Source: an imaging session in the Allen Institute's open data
# Running drives them, pictures hold them back: VIP cells in the visual cortex of a mouse that mostly sat still

For most of an hour, the VIP interneurons in this patch of primary visual cortex did very little. Their owner sat on her wheel, watched familiar pictures flash by and licked about every four seconds. Her pupil swelled with each bout of licking and each drop of water, and the cells barely stirred. Then, in the last minute of the task, the mouse began to run and kept going, with brief pauses, for more than ten minutes. The pictures stopped partway through that run, and the cells' activity quadrupled before settling at about double.

That accident of timing helps separate two influences that are usually tangled. Most of the drive to these cells came with running, and the screen appeared to decide how much of it was expressed. Its control was surprisingly specific. Seven of the eight pictures kept the resting population nearly silent, while the eighth let part of it be active for a minute at a time.

## The cells and the experiment

VIP cells are inhibitory neurons named for the vasoactive intestinal peptide they make. Other work has shown that they inhibit somatostatin interneurons, which in turn inhibit pyramidal cells, so VIP activity can free the cortex from inhibition. Somatostatin cells inhibit VIP cells in return. Locomotion activates VIP cells, partly through nicotinic acetylcholine receptors, but during visual stimulation it activates somatostatin cells too (see Pakan et al., 2016). Many VIP cells are suppressed by high-contrast patterns, which somatostatin cells prefer (Millman et al., 2020). Only the VIP side of this contest was recorded here.

The mouse was a head-fixed, 20-week-old female with the calcium indicator GCaMP6f in her VIP cells. One plane was imaged, 175 micrometres deep in upper layer 2/3. It held 23 fluorescent sources. Nine were clear cell bodies, and the rest were faint and probably include dendrites and out-of-focus cells. "Activity" below is the mean fluorescence of the nine, as a percentage above their quiet resting level, and is not proportional to firing rate. Changes in it are given in percentage points.

The session began with five minutes of grey screen. An hour of change detection followed: a natural picture appeared for 250 ms every 750 ms and repeated until another replaced it, and licking at the change earned water. Occasionally a flash was omitted. The mouse knew the eight pictures from 17 earlier sessions. Five more minutes of grey and ten showings of a 30-second film ended the session.

This mouse relied heavily on timing. She began a bout of licking every 4.3 seconds (median) and spoiled 683 of 805 trials by licking early. She even licked every 5.2 seconds at the blank screen before the task. She did use her eyes as well: at equal time since the last bout, a change of picture raised the chance of a new bout from 32% to 56%. She ran for only 10% of the task.

## 1. Running brings about 60% less activity during flashed pictures than on grey

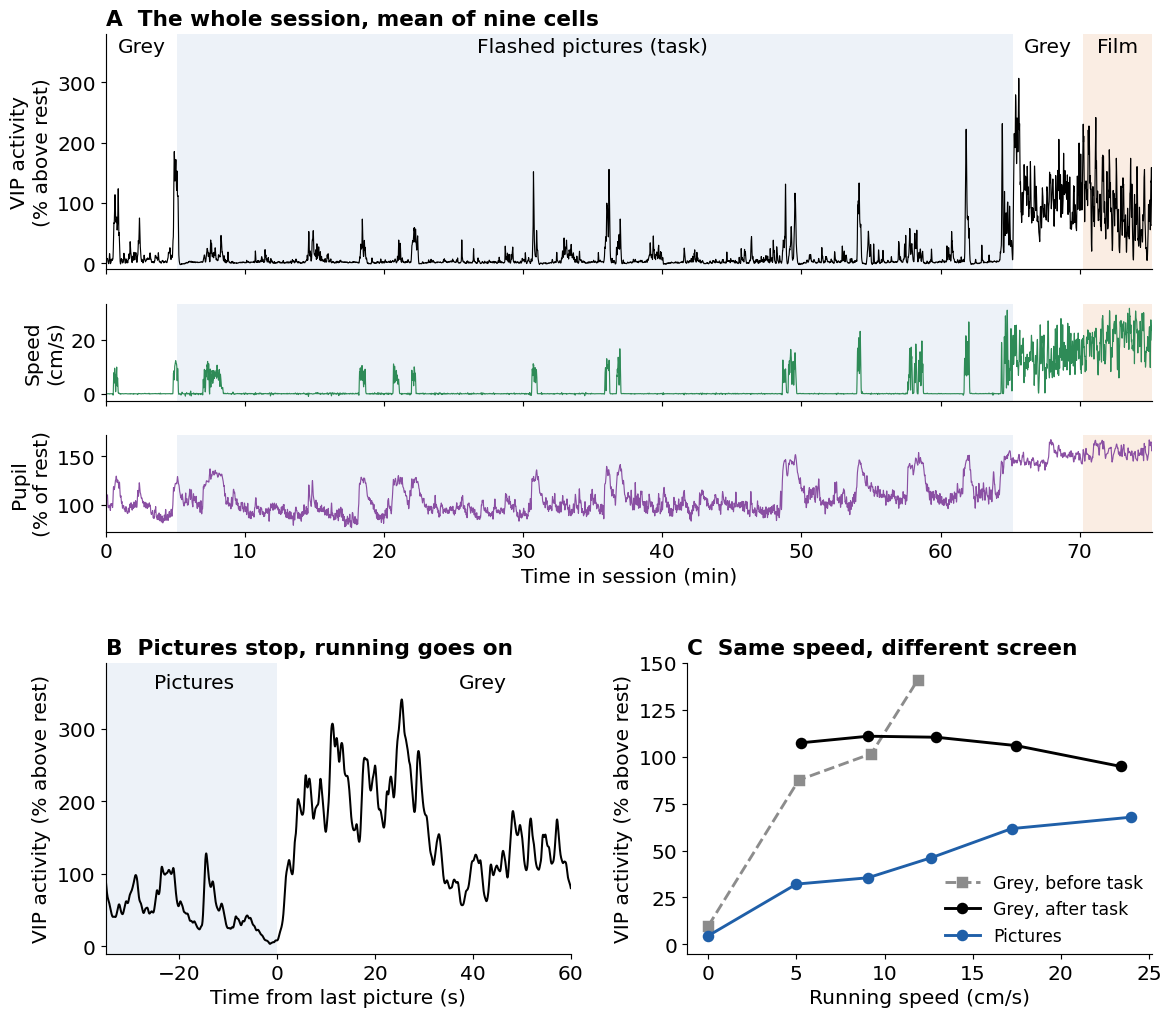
During the task, activity averaged 5% when the mouse was still and 42% when she ran (panel A). All nine cells rose with running. Yet 42% was well short of what they could do. Running in front of a grey screen gave 109% before the task and, at matched speeds, 108% after it (panel C). The first figure rests on just two short runs, but its agreement with the second, an hour later, argues against drift in the recording. All nine cells were more active on grey in both comparisons.

The end of the task showed the release directly (panel B). Activity averaged 52% over the last 30 seconds of pictures and 205% over the first 30 seconds of grey, and all 23 sources rose. Speed changed modestly, from 13 to 16 cm/s, and the pupil did not widen. The dip at the last picture followed a brief halt in running. The population then passed 100% within two seconds, overshot for half a minute, and settled. For the rest of the five minutes it never fell below 30%.

The likely mechanism is that each picture recruits inhibition, plausibly from somatostatin cells, which outlasts the half-second gap before the next. A screen that is blank two-thirds of the time can then act as a continuous brake. The overshoot may be a rebound from an hour of that inhibition. It could also reflect the end of the task and of licking, which happened at the same moment and only once. The brake was also less evident at the start. The first few pictures met a running mouse and lowered activity only from 146% to 113%, and the cells fell silent when she stopped.

## 2. One familiar picture leaves some of the cells active

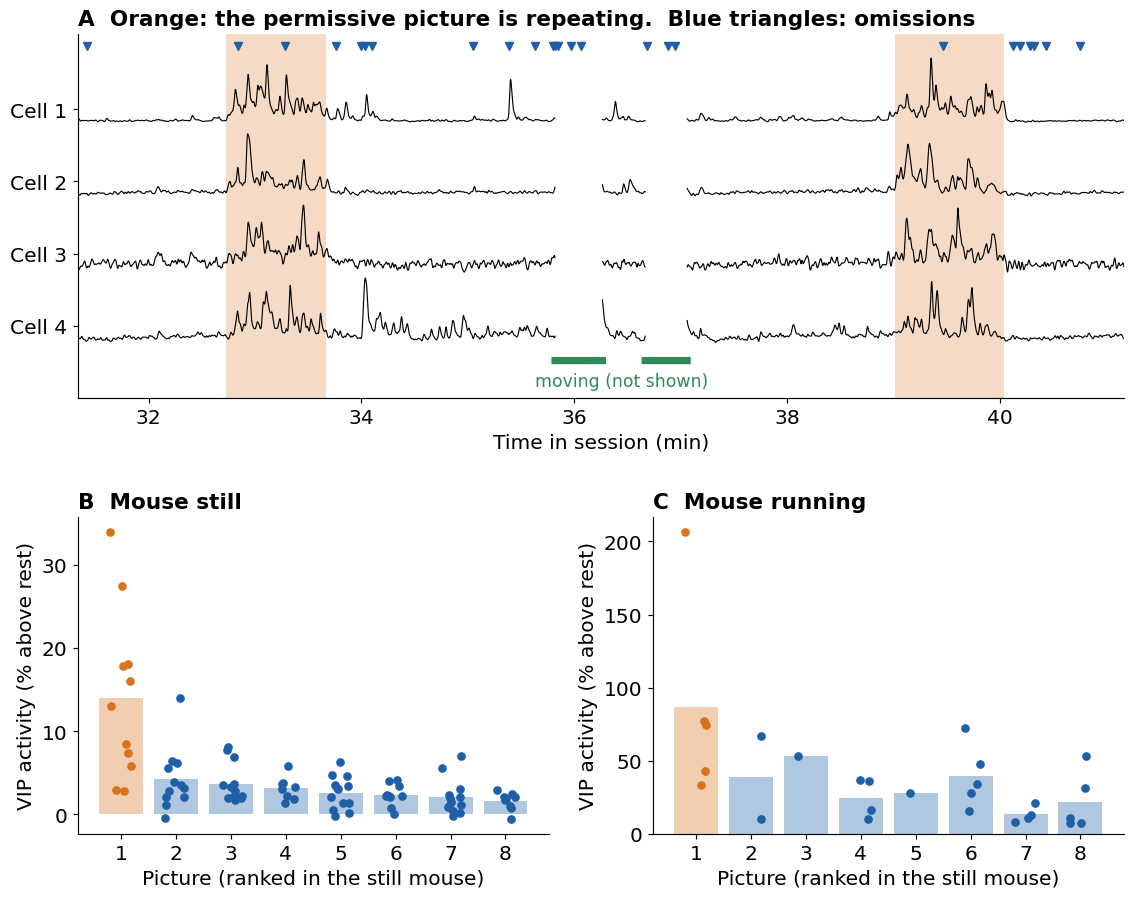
Because the mouse licked early so often, changes were postponed and one picture could repeat for a minute or more. These long stretches revealed that the pictures were far from equivalent. With the mouse still, activity averaged 14% during one picture (im062 in the Allen set) and 2.8% during the other seven. Panel A shows four of the most affected cells, each scaled to its own peak. In panels B and C each dot is one stretch of repeats.

This permissive picture was the best of the eight for seven of the nine cells and for 20 of all 23 sources, although two cells supplied three-quarters of the population's increase. The dependence on picture was much stronger than when picture labels were shuffled among the 89 stretches (p < 0.001). The permissive picture gave 14% in each half of the session. It also led during running, with 87% against 28%, though from only five stretches, one far above the rest. Pupil size and gaze direction did not account for it. The mouse licked somewhat more during this picture, but the difference remained when she was not licking (11% against 3%).

The activity looked more like a state than a series of visual responses. It came in irregular waves lasting seconds. After a switch to the permissive picture, it was only 4% in the first second and a half and reached 15% after four to eight seconds, although drinking the reward may have delayed it. After a switch away, it fell from 18% to 3% within a few seconds. In the most affected cell, the ripple locked to the flashes was just a fifth of the mean level. That cell climbed during each gap and was knocked down by each flash, even of its best picture.

The simplest guess is that this picture puts little contrast on the part of the visual field served by this patch, and so recruits little inhibition. Neighbouring VIP cells would share the preference because they share the inhibition. The pictures themselves were not available to test this. Weak inhibition is probably not the whole story, because the picture did not act like a blank screen. One cell reached 28% with it and only 3% at rest on grey, which suggests some real excitation. Another did the reverse, with 3% against 14% on grey.

## 3. The omission ramp is large mainly when the mouse runs

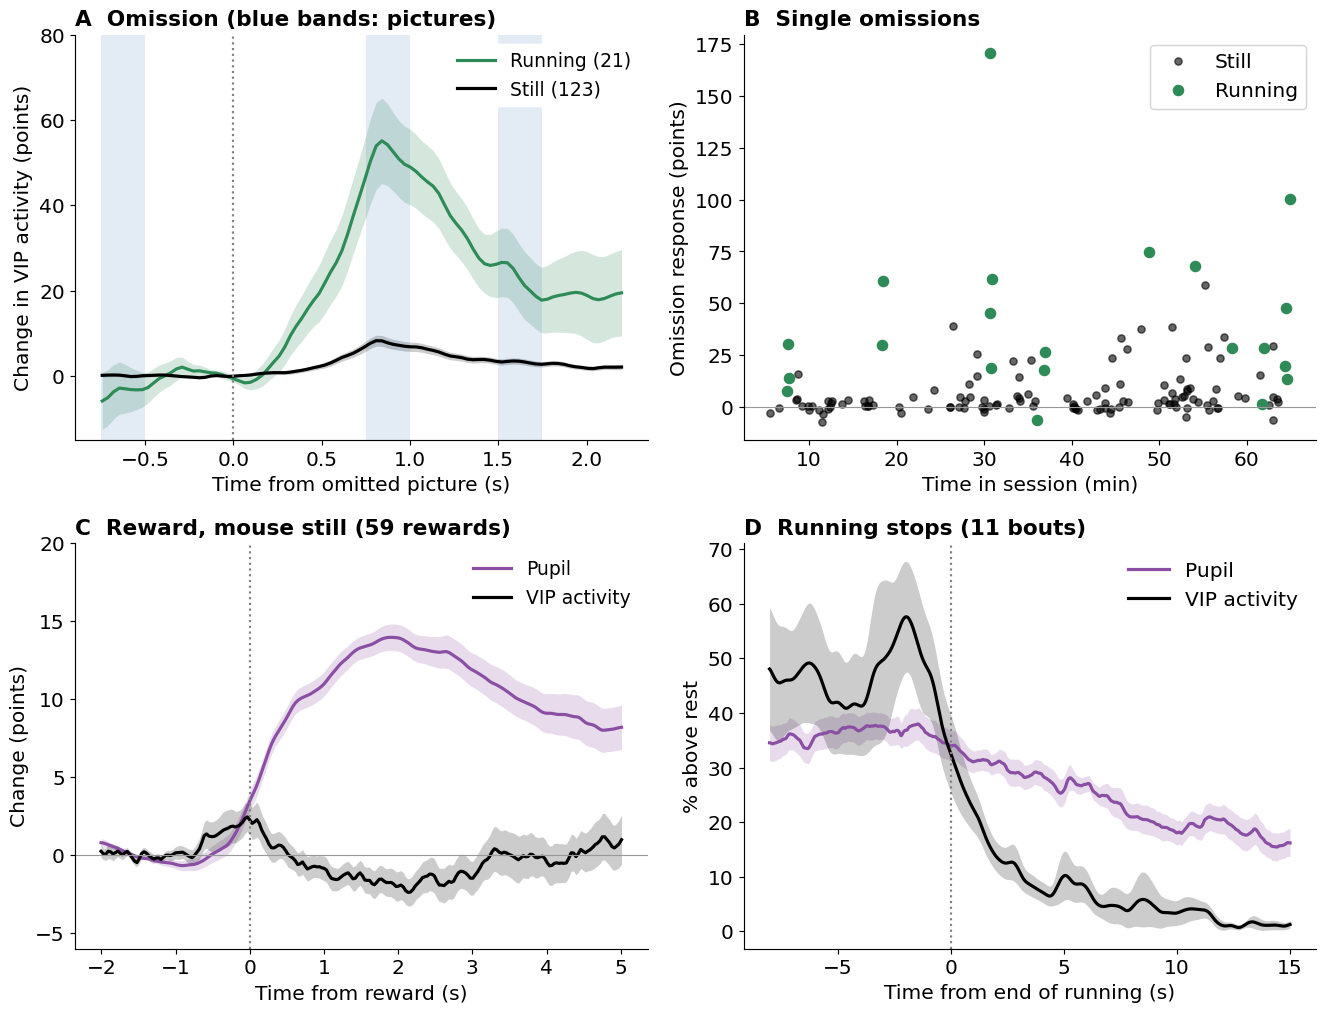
VIP cells are known to ramp up when a familiar picture is omitted (Garrett et al., 2020), and all nine did so here. Activity climbed through the long gap and peaked about 0.8 seconds after the missing flash, turning down within a tenth of a second of the next picture's arrival (panel A).

The ramp averaged 41 points over 21 omissions during running (95% interval 26 to 59), on top of an already high level, and 6 points over 123 omissions at rest (4 to 8). Running speed did not change at the omission. A single omission stood out from 95% of ordinary flashes on 76% of occasions during running, but on only 28% at rest (panel B). One cell, the one most affected by the permissive picture, supplied half of the resting response and 40% of the running one.

The preceding picture may matter too, though the evidence is modest (p about 0.04). At rest, the ramp was 11 to 14 points after three pictures, including the permissive one, and 2 to 5 after the other five. The resting ramp also grew from 1 point in the first quarter of the task to 9 in the last, a trend that pupil size and picture identity did not explain.

These dependences fit a brief release from the brake, in which what emerges depends on how much drive is waiting and how much inhibition lingers. The end of the task, in effect a single endless omission, is consistent with this. The cells needed 0.3 to 1.8 seconds from the first missing flash to get halfway to their grey-screen level, although they were also recovering from the halt in running. Only the cell that dominated the omission response got there within the 0.75 seconds that an omission allows. Electrical recordings in this task have likewise been read as an after-effect of the previous picture (Nitzan and Buzsáki, 2025). Since the gap never varied here, a signal of surprise or learned timing, amplified by running, cannot be excluded.

The mouse did react to omissions. When not already licking, she started at the next picture on 44% of occasions, against 19% expected from her rhythm. Resting ramps tended to be larger when she went on to lick, reaching 5 points against 2 before the picture arrived, but the link was uncertain (p = 0.09).

## 4. Under most pictures, a wide pupil and a reward are not enough

VIP cells are often treated as a cortical readout of arousal. This mouse provided hundreds of small tests of that idea, because her pupil pulsed with her licking. In 505 unrewarded bouts at rest, the pupil began to widen about half a second before the first lick and peaked one second after it, 10% larger in diameter. VIP activity rose by about 1 point. A small, sharp blip at the lick itself tracked movement of the brain and mostly vanished when that was accounted for.

Water did no better (panel C). Across 59 rewards at rest, the pupil widened by 13% while activity changed by −1 point (95% interval −2.6 to +0.4). No slow rise followed in the next few seconds. The change of picture that earned the reward evoked at most a couple of points.

The ends of runs also separated pupil and cells (panel D). Activity had halved about a second after the mouse stopped, whereas the dilation took ten seconds or more. With the pupil 30 to 45% wider than its resting size, activity was 41% if the mouse was running and 4% if she was still, though such still moments totalled only 42 seconds and mostly followed runs.

Given a more favourable screen, however, the cells did follow arousal without running. During the permissive picture, a lick bout raised activity by 5 points, against almost nothing during the other seven, although the pupil widened equally. Resting activity correlated with pupil size at 0.37 during that picture and 0.09 across the rest. On the opening grey screen, the population reached 80% during one long dilation with the wheel motionless. Likewise, resting omissions that arrived while the pupil was widening gave ramps of 8 points, against 3 while it was narrowing. Arousal therefore seems to provide a drive that most of the pictures conceal.

In other work, quick dilations accompany noradrenergic activity, and long dilations, such as those of locomotion, accompany sustained cholinergic activity (Reimer et al., 2016). The largest responses here may rest on the second kind of input. The cells' indifference to water contrasts with the cortex-wide VIP response to reward seen in mice first learning an auditory task (Szadai et al., 2022). Long training, or the continuing visual brake, could explain the difference. Calcium imaging could also miss a few extra spikes.

## 5. During a long run on grey, the cells go partly separate ways

On grey after the task, the population did not rise with speed. Activity was 108% at about 5 cm/s and 95% above 20 cm/s. It did rise with speed in the two short runs on grey before the task, so the plateau may belong to sustained running. During the task it climbed from 32% to 68% over the same range, but mostly because the cells were more active throughout the faster, later runs. Within a run, speed mattered little.

The flat average concealed opposite behaviours. Three cells became more active just after the mouse slowed (correlations with speed of −0.25 to −0.50), and one became more active when she sped up (+0.28). All four kept their sign in both halves of the period and after allowing for brain movement. Cells that all prefer running to rest can thus disagree about the details of a run.

Once the overshoot had passed, pairs of cells were only loosely coupled, with a mean correlation of 0.23, against 0.52 when the mouse ran during the pictures. The short runs on grey gave 0.55, so tight coupling does not require pictures and may come largely from shared swings as runs begin and end.

The partnerships carried over into the film. Pairs that fluctuated together on grey also shared their departures from the average film response (r = 0.68 across 36 pairs, p about 0.001). Similar partnerships were present at rest during the task (r = 0.62), though not clearly during its runs (about 0.2). A reasonable guess is that, beneath the swings they all share, the cells form smaller groups with inputs in common.

## 6. A film steers the running population while its activity fades

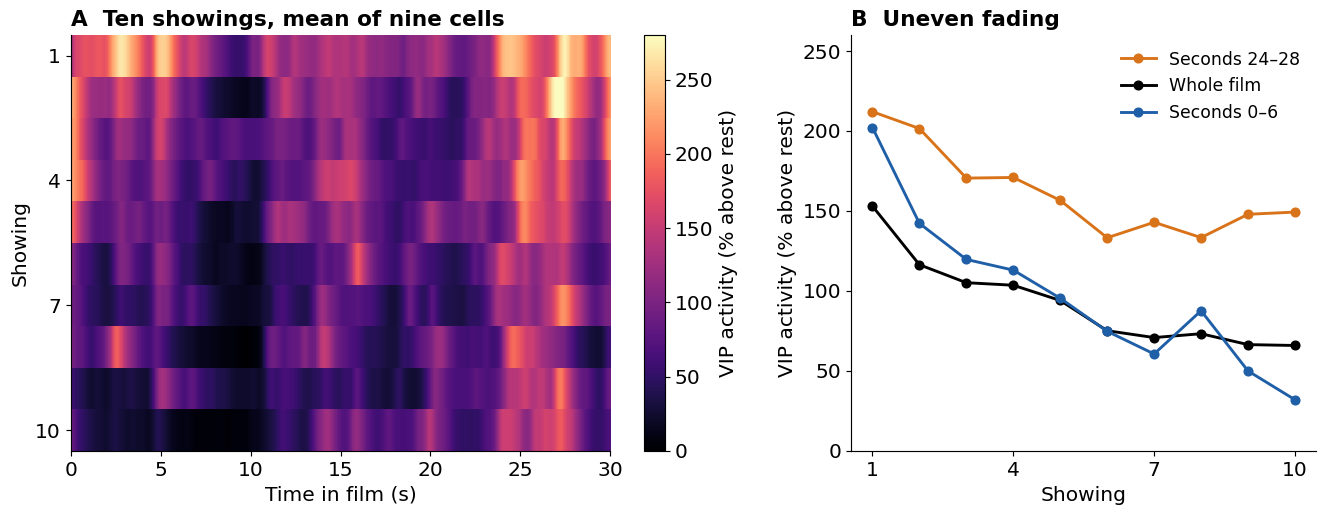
Cells that had barely registered individual flashes followed the film closely. Every source repeated its time course more faithfully than chance, and the median cell body had a correlation of 0.47 between single showings. The cells largely rose and fell together (panel A). Activity sank to 34% between about the eighth and tenth seconds and reached 163% between seconds 24 and 28. The film thus pushed the population both below and above its grey-screen level of a little over 100%.

The mouse also tended to run faster in the later scenes, at 25 against 17 cm/s. Allowing for speed and for the pupil, which was measurable about half the time, lowered the repeatability only to 0.41, so most of the pattern appears to be visual.

Activity fell from 153% on the first showing to 66% on the tenth (panel B). All nine cells declined, although the mouse ran at 18 to 19 cm/s on both showings. The opening six seconds lost most of their activity, going from 202% to 32%, while the late peak went only from 212% to 149%. The film kept its hold, since the swing from trough to late peak was as large on the last showing as on the first. Bleaching or loss of focus should have dimmed all scenes alike, and activity had been steady through the preceding minutes of grey.

Novel pictures are known to excite VIP cells and familiar ones to suppress them (Garrett et al., 2020). The fading could be a fast version of that shift, or ordinary adaptation, or a waning of drive late in a long run. Whatever its cause, the late peak exceeded the grey-screen level on every showing, which again suggests that vision can excite these cells as well as restrain them.

## What this suggests about the circuit

In this one mouse, VIP activity was highest when two conditions were met: the animal was running, and the screen was blank or showed something the cells tolerated. A missing flash, a permissive picture and the end of the task can all be read as releases from one brake, lasting a second, a minute or five minutes, with the picture probably adding some excitation. That reading is an inference, since neither the inhibiting cells nor the cholinergic input was observed, and nine neighbouring cells cannot speak for the whole of visual cortex.

If it is right, the disinhibition that VIP cells provide may be decided locally. Running and arousal would offer it broadly, and each patch of cortex would take it up according to what falls in its part of the scene. A patch looking at another part of the screen should then have a different permissive picture, and the somatostatin cells beside these nine should respond least to this one.

